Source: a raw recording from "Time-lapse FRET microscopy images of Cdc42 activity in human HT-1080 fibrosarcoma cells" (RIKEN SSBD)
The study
Human HT-1080 fibrosarcoma cells expressing Raichu-Cdc42 (11 recordings) or Raichu-Rac1 (8 recordings) were replated on collagen-coated glass for about 1 hour and filmed during spontaneous random migration, to relate local GTPase activity to edge protrusion and retraction.

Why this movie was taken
It is one of the Raichu-Rac1 recordings, in 10% serum with no stimulus or drug recorded. Two panels show the same field at the same time (widefield, 60x oil). Left, grey: CFP + FRET (YFP) emission, meaning sensor amount, not activity. Right: FRET/CFP ratio, reporting Rac1 activity, blue (1.69) through green and yellow to red (2.30); brightness follows sensor intensity and very dim areas are black. Each panel is 123 µm wide, 0.329 µm per pixel. There are 121 consecutive frames; the interval is uncertain (archive 10 min; about 1 min inferred more likely), so cite frame numbers. Channels were background-subtracted and smoothed. There is no bleaching correction, so slow whole-cell colour drift may be technical; fine speckle is noise, and ratios at dim edges or on debris are unreliable.

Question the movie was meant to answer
How, if at all, does local Rac1 activity relate to movements of the cell edge?

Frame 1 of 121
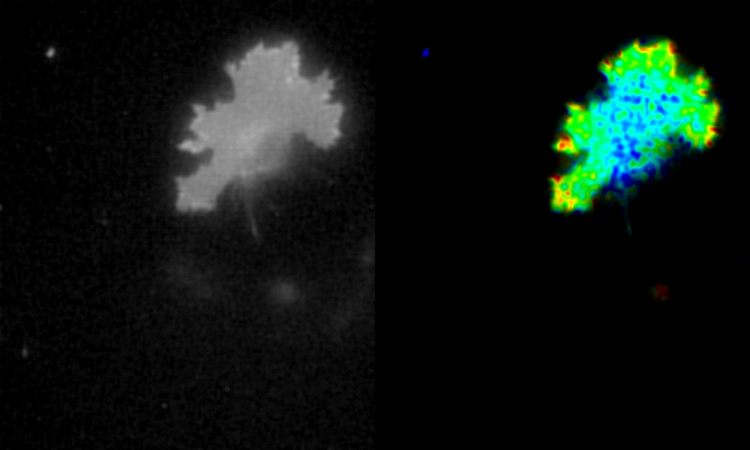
The system is a single HT-1080 fibrosarcoma cell crawling on collagen, and the experiment asks whether Rac1 switches on where its edge advances. In migrating cells generally, GEFs load Rac1 with GTP and GAPs turn it off. Active Rac1 recruits the WAVE complex, Arp2/3 then builds branched actin, and the polymerising network pushes out a lamellipodium. Adhesions hold new ground while myosin contraction retracts other parts. In Raichu-Rac1, GTP loading folds Rac1 onto a PAK-derived binding domain and raises FRET, so the ratio reports the local GEF–GAP balance.

The cell is already spread, about 55 µm across, with several flat lobes whose jagged margins suggest spikes or adhesion-anchored points separated by concave bays. A thin process, probably a retraction fibre, trails from the opposite, lobe-free side, where blur suggests a thicker cell body. This layout hints at a front and rear, but one frame cannot show which edges are moving.

Sensor is fairly even across the spread area, yet Rac1 activity is graded: high in the peripheral lobes, low centrally and lowest toward the fibre. That fits Rac1 activation at protrusive membrane, although sensor on internal membranes may lower the central ratio, and the extreme values at the dim rim are untrustworthy.

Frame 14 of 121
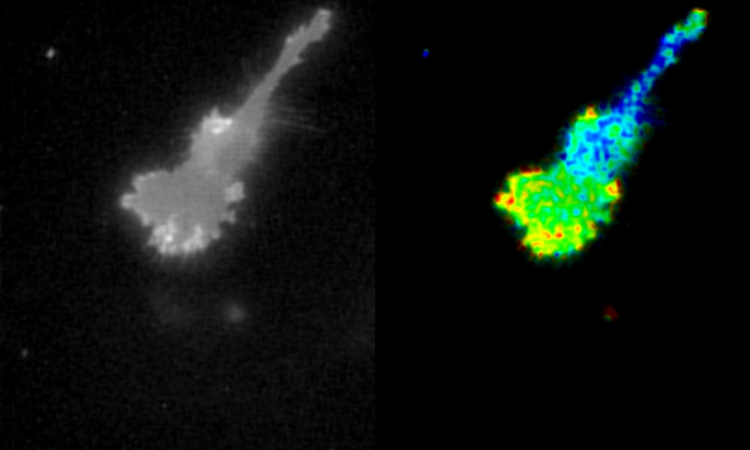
The cell breaks its multi-lobed symmetry and comes to favour one dominant front. One peripheral lobe, beside the early fibre, gains Rac1 activity over frames 1–7 while still narrow, and advances about 17 µm by frame 14, fanning out as it goes. Its edge moves at a nearly steady 1.2–1.5 µm per frame, both while activity climbs and after it eases from frame 8, so activity does not simply set protrusion speed. Brighter sensor patches at this margin probably mark ruffles or thicker membrane; the ratio should largely cancel thickness.

The competing side lobes lose their high-Rac1 rims and shrink by frame 10, leaving retraction fibres, probably as myosin pulls against remaining adhesions. The far lobe narrows into a low-Rac1 tail, yet its tip is a second growing end: it pushes out about 10 µm by frame 7 with high Rac1, then only about 5 µm more as its ratio falls to near the cell average by frames 12–13. The cell therefore stretches both ways. Winner-takes-all feedback, with Rac1 and RhoA opposing each other, could explain why one end prevails, but RhoA is not measured.

The first fibre was therefore a poor guide to the rear: the winning front grew beside it.

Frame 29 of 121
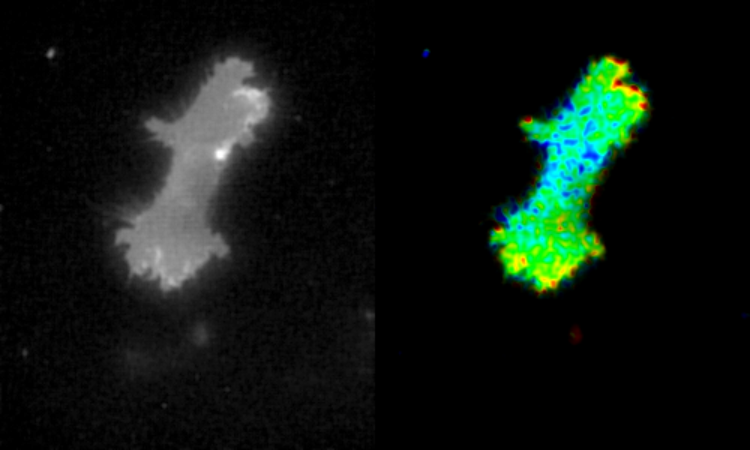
The cell abandons its long tail and rebuilds itself with two opposing fronts, so its single-front state was transient. The tail thins, its tip losing the raised ratio by frame 16, then recoils about 30 µm between frames 18 and 19, probably when its end adhesion fails under tension. It leaves a fibre and a sensor-rich, low-Rac1 knob, likely gathered membrane, which is bright enough for its low ratio to be credible.

Beside the tail base, a bud already Rac1-high at its tip in frame 14 fans out and advances about 18 µm, keeping a high-Rac1 rim. Release of membrane or tension might help it, but it began growing before the recoil. The original front also keeps creeping forward, about 10 µm.

A side lobe supplies the reverse case: it extends with high Rac1 to frames 21–22, then stalls and narrows. Its tip ratio reaches the cell average at frames 26–27 with the tip still near its furthest point, and it withdraws by frame 29, leaving fibres. Local Rac1 thus tracks protrusion, and here its loss comes a frame or two before withdrawal; whether it also leads protrusion is not resolved.

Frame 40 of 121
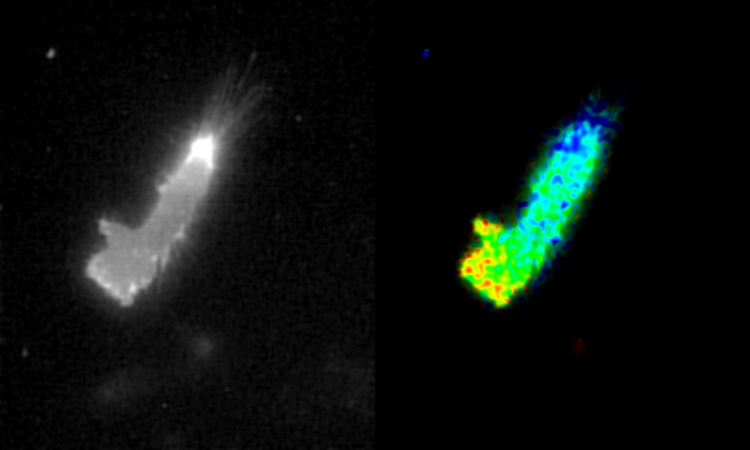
The cell resolves its two-front contest in favour of the original front: the newer front, which had fanned out beside the tail base, becomes the rear, so polarity keeps the direction first taken by frame 14. Rac1 activity drains from the newer lobe's interior and then most of its rim over frames 33–38. Its tip still gains about 5 µm to frame 35, then narrows into spikes and recoils roughly 30 µm between frames 38 and 40. Here Rac1 loss precedes collapse, consistent with branched actin and new adhesions no longer being renewed until contractile tension, probably myosin-driven, detaches the end. A fan of retraction fibres and a bright, low-Rac1 knob remain, as after the first tail recoil.

The surviving original front turns sideways. Its low-Rac1 flank withdraws while the other side creeps outward about 13 µm, and activity there strengthens, most broadly by frame 40. Opposite changes in one cell argue against bleaching. Competition for Rac1 activators or RhoA at the rear could explain why the newer front lost, but neither is measured.

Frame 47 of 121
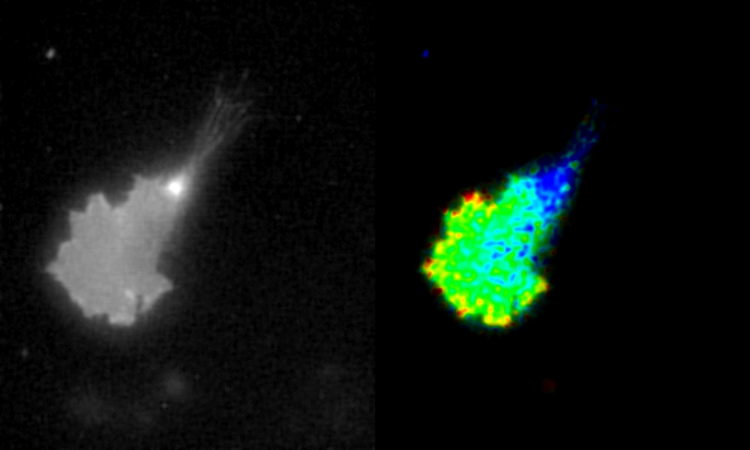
The cell now settles into a single broad front and drags its rear in. The surviving front fans out steadily over frames 40–46, gaining about 11 µm at its leading side and keeping its highest Rac1 activity along the margin, as expected if WAVE–Arp2/3 actin assembly drives the spread. The flank that was withdrawing reverses: it gains Rac1 activity by frame 42 and pushes out a lobe.

A bud on the low-Rac1 shaft is Rac1-high at its tip when it first appears in frame 41. It enlarges, then loses most of that activity by frames 45–46 as it merges into the widening body, so high Rac1 marks the onset of growth more than its upkeep.

Even the rear makes a brief attempt to regrow. Just beyond the knob, Rac1 activity rises slightly above the cell average at frames 42–43, and a small stub pushes about 4–5 µm out over the retraction fibres by frame 44. Its activity has drained again by frame 46. The knob stays anchored until then, and tail and knob recoil about 13 µm by frame 47. Anchorage probably fails under tension from the advancing front and myosin, neither measured.

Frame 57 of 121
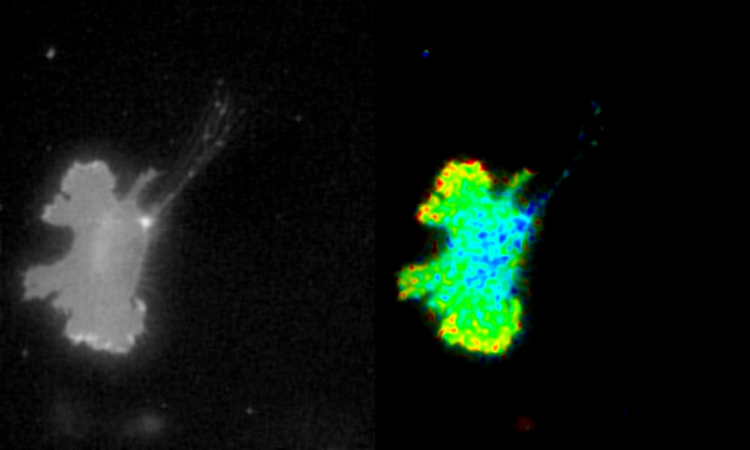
The cell splits its broad front into competing lobes, so the single front described at frame 47 was transient. Two opposed lobes each advance about 10 µm and keep Rac1-high margins, with bright sensor patches, probably ruffles, at one. A middle lobe gains about 8 µm, mostly by frame 54, then nearly stalls as its ratio eases. The margin between lobes stops advancing and becomes a bay, consistent with patchy Rac1 activation limiting where Arp2/3 actin assembly continues.

Beside the rear knob, a bud appears by frame 48 and fans out with high Rac1 through frame 54. One corner is already being drawn into a thin fibre at frames 53–54; that half loses its raised activity at frame 55 and goes, while the other half eases and narrows to a spike by frame 57 whose tip is still somewhat active. Rac1 loss and withdrawal run together here, with no clear delay. The corner on the rear flank also loses activity and withdraws.

The low-Rac1 knob shrinks and slides about 15 µm inward without another abrupt recoil. The cell is probably reabsorbing gathered membrane as the remaining adhesions yield, leaving thinning fibres.

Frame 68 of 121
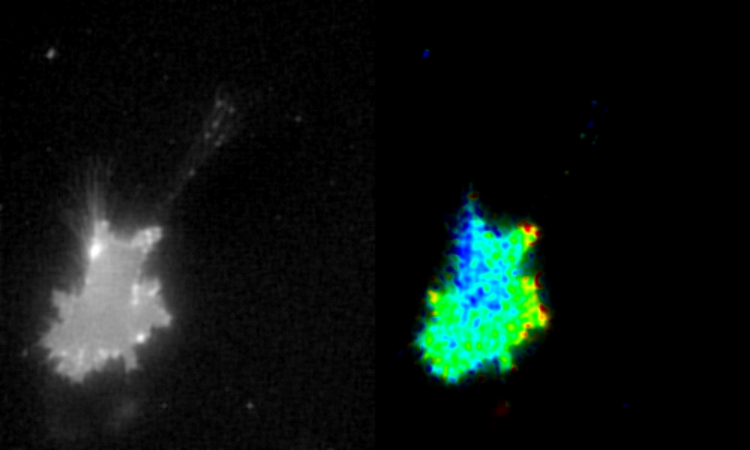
The cell turns again, collapsing one of its two opposed lobes into a new rear while Rac1 activation shifts to a former rear flank. The middle lobe and the bud beside the old knob shrink first, with the lobe reduced to a low-Rac1 spike by frame 61. The losing large lobe narrows while its tip still gains a few micrometres. Its interior activity drains by frame 64 and its tip's by frame 66, then it recoils about 20 µm between frames 66 and 68, leaving fibres and a bright, low-Rac1 knob. The order seen in the earlier lobe collapse recurs, suggesting that Rac1 loss permits collapse, with failing adhesions, probably under myosin tension, setting its moment.

The opposite lobe advances about 9 µm, mostly by frame 64 with high Rac1, then nearly stalls at its leading edge as activity falls. Meanwhile, Rac1-high buds enlarge along the flank from about frame 63, and another grows where the old knob was absorbed. Rear identity is therefore reversible, probably because activators can be recruited anew. The simultaneous opposite changes argue against bleaching.

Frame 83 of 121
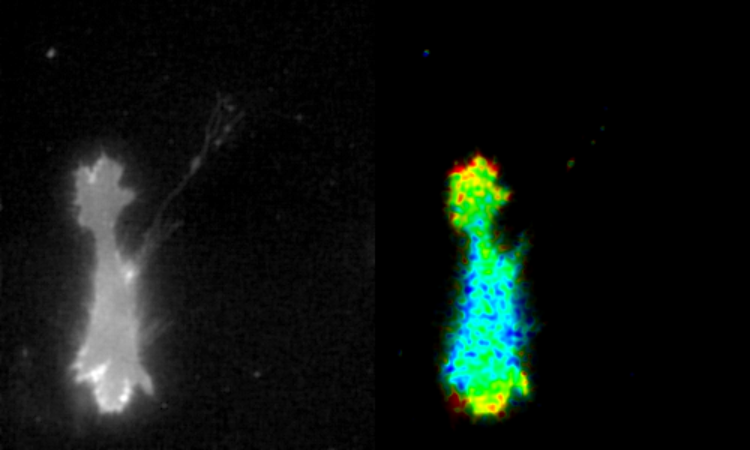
The cell rebuilds a front from the stump of its newest rear and ends strongly bipolar, so the turn described at frame 68 did not last. The low-Rac1 knob itself does not grow: it stays on the flank and fades by about frame 72, its membrane probably reabsorbed. Just beyond it, among the fresh retraction fibres, the stump forms a small bump that gains Rac1 by frames 69–70 and is a blunt, Rac1-high tip by frame 71. It advances about 18 µm by frame 83, fanning out beyond a narrow, low-Rac1 shaft. Rac1 was probably reactivated there, perhaps because recoil released tension or membrane, neither of which is measured.

The opposite front regains Rac1 at its margin by frame 71 and advances about 12 µm, with bright patches that are probably ruffles. By frame 83 it has narrowed, and high Rac1 is confined to its tip.

The losers flank this axis. One side loses activity by frame 71 and withdraws by frame 73; a lobe opposite dims by frame 75 and collapses by frame 78. The neighbouring bud extends about 11 µm with high Rac1 to frame 78. Its tip narrows and eases at frame 79, drops to about the cell average by frame 80 after slipping back only a few micrometres, and recoils about 25 µm at frame 81. Rac1 loss again comes before collapse, but here by only a frame or so.

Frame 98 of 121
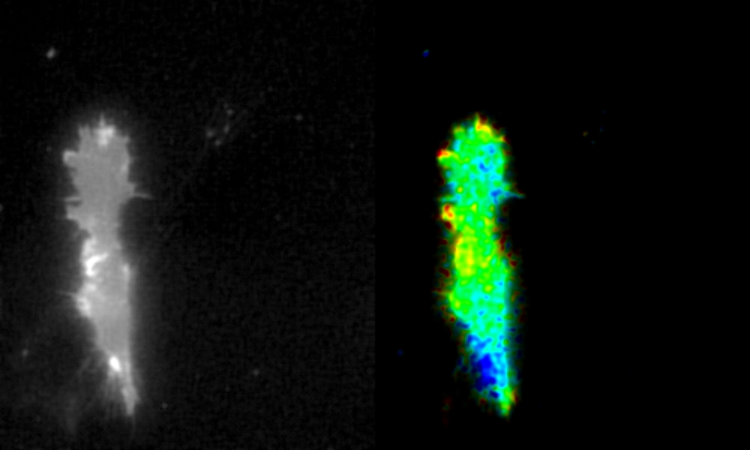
The cell resolves its bipolar state by turning one front into a tail, then starts a new front along the formerly quiet shaft. The losing front gains about 7 µm by frame 89, but its Rac1-high area shrinks from frame 87 and nearly vanishes at frame 90, just as the edge turns back. By frame 93 it has given this ground back and tapered, with a sensor-rich, low-Rac1 patch behind it, probably folded membrane. Its tip keeps a modest ratio and stays attached. Rac1 decline thus starts two or three frames before retraction, which is gradual rather than a recoil.

The winning front advances about 12 µm but slows after frame 93 as its ratio eases. Meanwhile Rac1 rises in the shaft from about frame 93. A Rac1-high bud on one flank is clear by frame 95, and by frame 98 that flank carries bright, ruffle-like patches and the neck has filled out. Activators may have shifted there; bleaching would not explain these opposite changes.

A bead on the old retraction fibre slides into the cell by frame 98, probably returning membrane and leaving distal fragments.

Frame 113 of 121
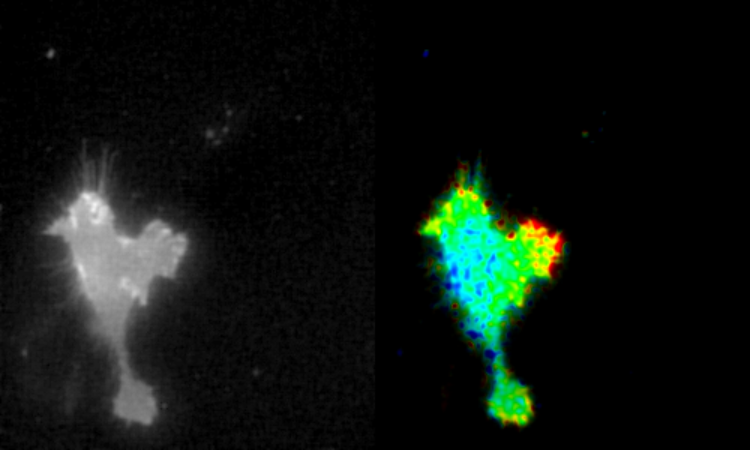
The cell moves Rac1 activation from its winning front to its flanks, and that front collapses. The front loses most of its activity by frame 100, narrows by 103 while its edge gives back only a few micrometres, then recoils about 20 µm between frames 104 and 106, leaving a fan of fibres. The delay again suggests that lost Rac1 stops lamellipodial renewal before adhesions give way, probably under myosin tension.

The active flank widens with high Rac1 through frame 105, then loses it by 111 and draws in. On the opposite side, a small Rac1-high bump at frame 103 becomes a bud that advances about 15 µm after frame 105. It is now a broad, strongly active lobe, so it is probably the next front. Activators may be redistributing, but none is imaged.

The supposed tail was not committed to retraction: its modestly active tip fans out to about 14 µm wide beyond a thinning, low-Rac1 shaft. Persistent Rac1 and adhesion probably allowed this regrowth. Activity also returns at the collapsed front, so far with little advance.

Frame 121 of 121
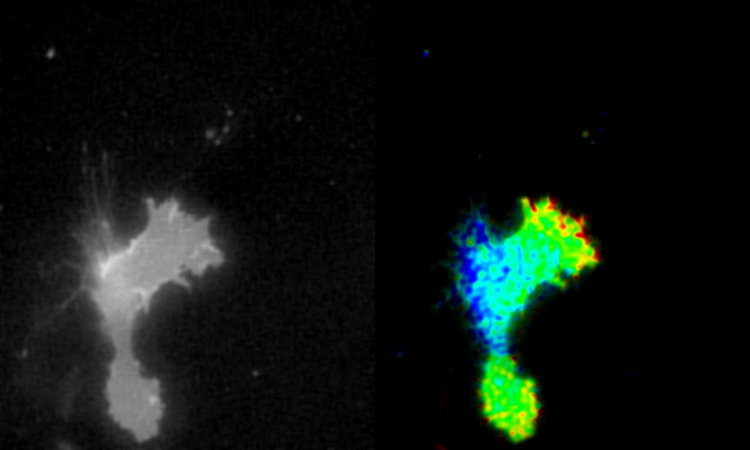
The cell makes the Rac1-high bud its main front and collapses the old front into a low-Rac1 rear, so that front's brief reactivation came to nothing. Its activity shrinks to the tip by frame 116 and is low by frame 118, while the edge still holds. It then recoils roughly 20 µm by frame 120, leaving fibres and a sensor-rich, low-Rac1 patch, probably gathered membrane. Rac1 loss again precedes adhesion failure, probably under myosin tension.

The new front advances about 12 µm and broadens, its high Rac1 confined to the outer margin, consistent with Arp2/3-driven spreading. The former tail tip also creeps about 5 µm further and thickens back into its low-Rac1 shaft, so the cell ends with two Rac1-active lobes across a quiet body.

Over the movie, high local Rac1 marks where growth starts, and its loss usually comes before retraction, by one to several frames. The exceptions (growth continuing as activity eases, loss that merely coincides with withdrawal) suggest that adhesion and tension also decide. The link is correlative.

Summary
This HT-1080 cell moves by repeatedly choosing, dropping and replacing fronts. Known Rac1 biology suggests the machinery: active Rac1 drives WAVE–Arp2/3 actin assembly that spreads a lobe, adhesions hold it, and myosin tension pulls in lobes that are no longer renewed. Only sensor amount, Rac1 activity and cell shape are imaged here.

The cell began multi-lobed with Rac1-high lobes and a low centre (frame 1). One lobe became dominant by frame 14, and the tail recoiled by frame 19 as a second front grew beside its base. That second front lost activity over frames 33–38 and collapsed by frame 40, leaving the original front in charge. The original front broadened, then split into competing lobes by frame 57. One collapsed by frame 68, but a new tip grew from its stump into a front by frame 83. The opposite front was retracting by frame 93, yet its tip fanned out again by frame 113. The front regrown from the stump collapsed over frames 104–106. At frame 121 two Rac1-active lobes flank a quiet body.

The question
Local Rac1 activity follows edge movement closely, as a correlation. Relative to the rest of the cell, the most active fifth of the edge advanced about 0.7 µm per frame and the least active fifth retreated about 0.9. Within frames, activity ranks with movement over the next two frames (median correlation 0.56) but better with the preceding two (0.71). Two other Rac1 cells gave the same pattern. Along the whole edge, then, activity reflects recent movement at least as much as it predicts coming movement. New buds are usually Rac1-high when first seen (frames 41, 63–68, 103–113).

Large retractions show a clearer order: activity falls over frames 33–38 before collapse at 40, by 66 before 68, by 80 before 81, by 100 before 104–106, and by 118 before 120. Opposite changes within one cell, and no lasting fall in the whole-cell ratio, argue against bleaching.

The relation is not strict. Lobes advanced as activity eased (after frame 7; frames 33–35), and one bud lost activity and withdrew together (53–57). In HT-1080 cells elsewhere, Rac1 rises about 40 s before protrusion and falls during it (PMC8942371), a lead too short to resolve if frames are about a minute apart. One unperturbed cell cannot establish cause.

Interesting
1. Collapse lags Rac1 loss by one to several frames, and dimming tips may still advance (frames 33–40, 61–68). Adhesions may outlast actin renewal and set the moment of release. The order is fairly secure, the mechanism a guess. Image paxillin and actin with Rac1, inhibit Rac1 locally with light, and test whether blebbistatin lengthens the lag.

2. Growth restarts beside recoiled, low-Rac1 knobs. A stub beyond the knob of frame 40 regrew only 4–5 µm before recoiling, whereas a tip beside the knob of frame 68 became a front (frames 68–83). The knobs themselves faded. Released tension or membrane may favour reactivation nearby. The regrowth is clear; its cause is not. Sever tails by laser while imaging membrane tension and Rac1.

3. A tapering tail's modestly active tip fanned out beyond a low-Rac1 shaft (frames 98–121). Narrow shafts may isolate fronts, letting each sustain its own activation. This is tentative, since adhesion could explain it. Confine cells to dumbbell patterns of varied neck width, or photoactivate Rac1 in one lobe and measure the other.

